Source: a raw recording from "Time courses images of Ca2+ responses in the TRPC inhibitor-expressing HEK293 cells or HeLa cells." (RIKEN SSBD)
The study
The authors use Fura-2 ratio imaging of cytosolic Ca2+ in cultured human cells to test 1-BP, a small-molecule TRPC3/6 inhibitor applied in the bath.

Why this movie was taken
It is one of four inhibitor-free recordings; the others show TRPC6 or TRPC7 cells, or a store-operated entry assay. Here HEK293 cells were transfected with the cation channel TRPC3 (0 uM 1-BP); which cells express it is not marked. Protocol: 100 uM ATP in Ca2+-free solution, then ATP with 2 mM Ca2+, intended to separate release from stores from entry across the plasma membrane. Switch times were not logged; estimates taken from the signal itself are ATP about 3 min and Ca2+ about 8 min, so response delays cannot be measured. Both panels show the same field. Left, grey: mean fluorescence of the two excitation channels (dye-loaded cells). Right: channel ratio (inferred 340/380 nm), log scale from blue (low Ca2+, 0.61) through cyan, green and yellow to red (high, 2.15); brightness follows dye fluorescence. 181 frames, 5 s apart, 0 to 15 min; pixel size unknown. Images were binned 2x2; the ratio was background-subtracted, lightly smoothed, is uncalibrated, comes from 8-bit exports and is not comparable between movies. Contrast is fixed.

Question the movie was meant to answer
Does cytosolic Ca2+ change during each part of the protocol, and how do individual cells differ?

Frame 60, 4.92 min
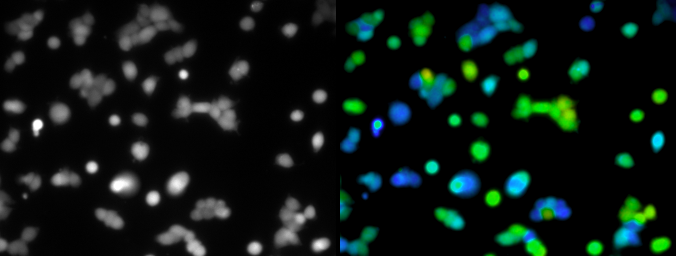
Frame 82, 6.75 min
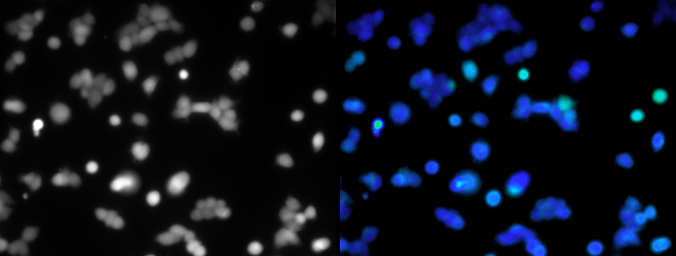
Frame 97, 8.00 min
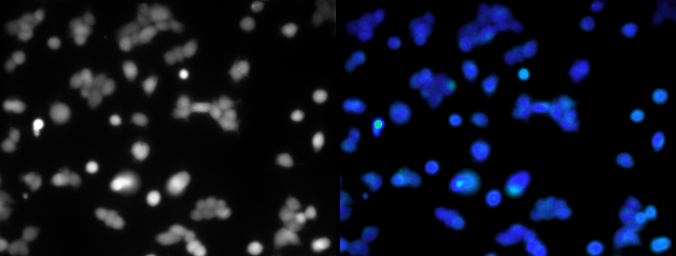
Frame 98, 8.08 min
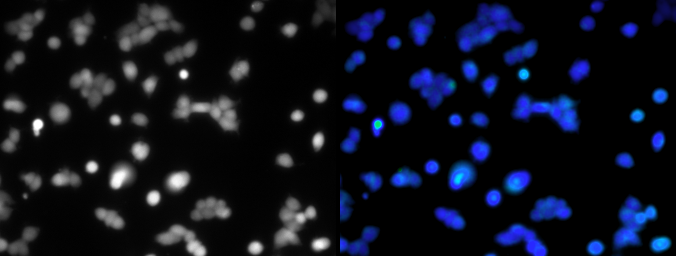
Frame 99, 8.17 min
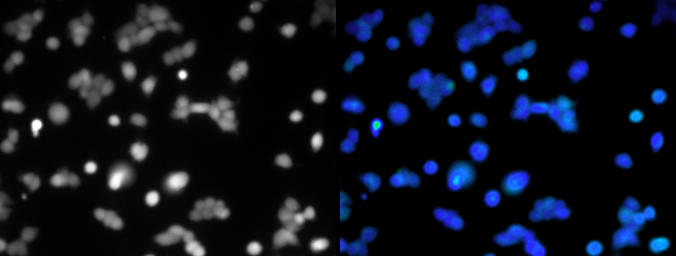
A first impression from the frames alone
Cells slowest to clear the ATP-evoked Ca2+ tend to be those with the strongest later Ca2+ entry. Seen: around 6.0-6.8 min the cells still raised are largely the ones that reach high ratios after 8.17 min, while the large top cluster clears fast and later barely rises. In the three cells at the bridged cluster's strong end, the uppermost is slowest to clear, first to rise and among the last to fall. The notes found that ATP response size and later entry are only weakly related; decay rate may be the better predictor. Exceptions are visible: the elongated single cell clears early but rises strongly, and the slow-clearing cell at the bottom of the lower central cluster is not its later riser. Inference: weak pumps or strong dye buffering could produce both features, as could longer IP3/diacylglycerol signalling in the same cells, or TRPC3 passing residual Ca2+ or altering Na+ and membrane voltage in nominally Ca2+-free medium.

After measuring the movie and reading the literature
Slow-clearing cells later take in more calcium
In one recording of human cells given ATP without outside calcium, 19 of the 26 cells with the longest internal calcium burst, but only 6 of the 27 with the shortest, rose strongly when outside calcium was returned, while the height of the first burst told nothing.

When ATP reaches these cells in Ca2+-free solution, stores empty into the cytosol and the signal decays. When Ca2+ is returned, some cells rise strongly and others hardly at all. The first reader proposed that slow decayers become the strong risers. In the TRPC3 movie they tend to: strong entry follows in 19 of 26 slow cells and 6 of 27 fast ones. It is a tendency, since 11 of 37 slower-than-median cells enter weakly and 13 of 42 faster cells strongly.

Over 79 cells, fall time to a quarter of the ATP peak correlates with entry at 0.58 (0.40 to 0.73), while peak height gives 0.07. The relation survives unclipped peaks, within-cluster comparison, small central regions and keeping the regions I had excluded. Widefield blur, binning or clipping is therefore unlikely to have made it, although one field cannot exclude field choice. The named cells are as described. The reader's visual cue, the level at 6.0-6.8 min, picks out strong cells among the slowest but does not rank the rest.

Early responders also enter more (-0.52) and respond for longer. With onset, brightness, area and peak held constant, fall time keeps about 0.4, with an interval above zero. Isolated cells agree raw (0.66), but their partial is unresolved.

TRPC7 only partly repeats it: 0.44, or 0.36 once two never-clearing cells are kept. The partial of 0.29 reaches zero, and isolated cells give 0.12. TRPC6 is not testable.

The cause is untested: there is no marker, vector control, pump block or influx assay. Dye brightness is unrelated to entry, and 0.5 mM EGTA makes residual Ca2+ unlikely. I lean towards shared ATP responsiveness, because onset predicts entry even in isolated cells of both movies. Slow clearance is nearly as likely to contribute: level-matched fall time keeps a partial of 0.42 in TRPC7, though 0.20 with an interval reaching zero in TRPC3. Alone it seems too small, with 1.3-fold slower falls against 5.8-fold larger entry on an uncalibrated ratio.

The passages read of the source, PMC9266111, give average time courses and no single-cell comparison. Nearest is slower clearance with larger store-operated signals after MCU deletion (PMC13197774). What is left as new is a moderate per-cell correlation in one TRPC3 field, a caution that add-back height may not report channels alone.

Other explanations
Slow clearance (pumps, mitochondria), about 35%. For: level-matched fall time tracks entry in both movies (0.41, 0.43), and in TRPC7 keeps a partial of 0.42 (0.08 to 0.64); slow TRPC3 cells also fall slowly after entry (0.50, n=35). Against: TRPC3 level-matched partial 0.20 reaches zero; isolated TRPC7 0.08; fall after entry unrelated in TRPC7 (0.15). Level-matched times differ 1.3-fold between strong and weak cells while entry differs 5.8-fold (TRPC7 1.7 and 7.4), so it is unlikely alone; the ratio is uncalibrated.
TRPC expression itself prolongs the Ca2+-free transient, about 15%. For: strong-entry cells are slower in both movies. Against: relation within weak-entry TRPC3 cells; not tested by any control.
Dye buffering, about 5%: brightness unrelated to entry, but brightness is an imperfect proxy for dye concentration.
Residual external Ca2+, below 5%: Ca2+-free solution contains 0.5 mM EGTA.
Image artefact creating the raw correlation, below 5%. Projection: not a z-projection but widefield, so overlapping or out-of-focus light mixes neighbours; isolated TRPC3 cells still give 0.66. Averaging, 2x2 binning and smoothing: 3x3 ROI 0.58. 8-bit export and colour limits: unsaturated grey 0.60, floor cells excluded 0.58, unclipped peaks 0.54. Excerpting: one field per construct, so field choice cannot be checked.

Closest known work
PMC13197774 (opened in excerpts) is nearest: MCU-knockout RBL-2H3 cells clear Ca2+ slowly and show a larger store-operated signal with slower initial rise. Same: slower clearance with larger entry-phase Ca2+. Differs: a genotype contrast with thapsigargin, not natural variation among ATP-stimulated cells.
PMC9266111 (source, opened in excerpts): same protocol and cells, averages only in the passages read.
PMC9253791 (a check returned one Methods passage; abstract): diacylglycerol sensitises TRPC3; no release-duration data seen.
PMC4985122 (abstract only): T-cell ageing alters rise and decay without amplitude; different system.
Left as new: the per-cell link between duration, rather than height, of ATP release and later entry in one TRPC3 field. Ten searches of titles and abstracts found no such report; weak evidence of absence.

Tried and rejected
Brightness, area, resting ratio, peak height and field position do not predict entry. Residual ratio at 6.0-6.8 min is weak over all cells in both movies (0.15, 0.17). Late onset as sole cause: rejected in TRPC3 (early-only 0.44), not in TRPC7 (0.22, p=0.14). Two entry classes fit better than one (BIC 222 vs 238), three about equally (221), so classes do not map transfection. Four TRPC3 regions (48, 57, 58, 66) and three TRPC7 regions (36, 20, 69) were excluded by eye; keeping those that pass the peak threshold leaves 0.58 and 0.44. t25 was one of several decay measures tried and is not pre-specified; all decay measures were positive in TRPC3 (0.36-0.59). A check crashed and was repeated in a check.

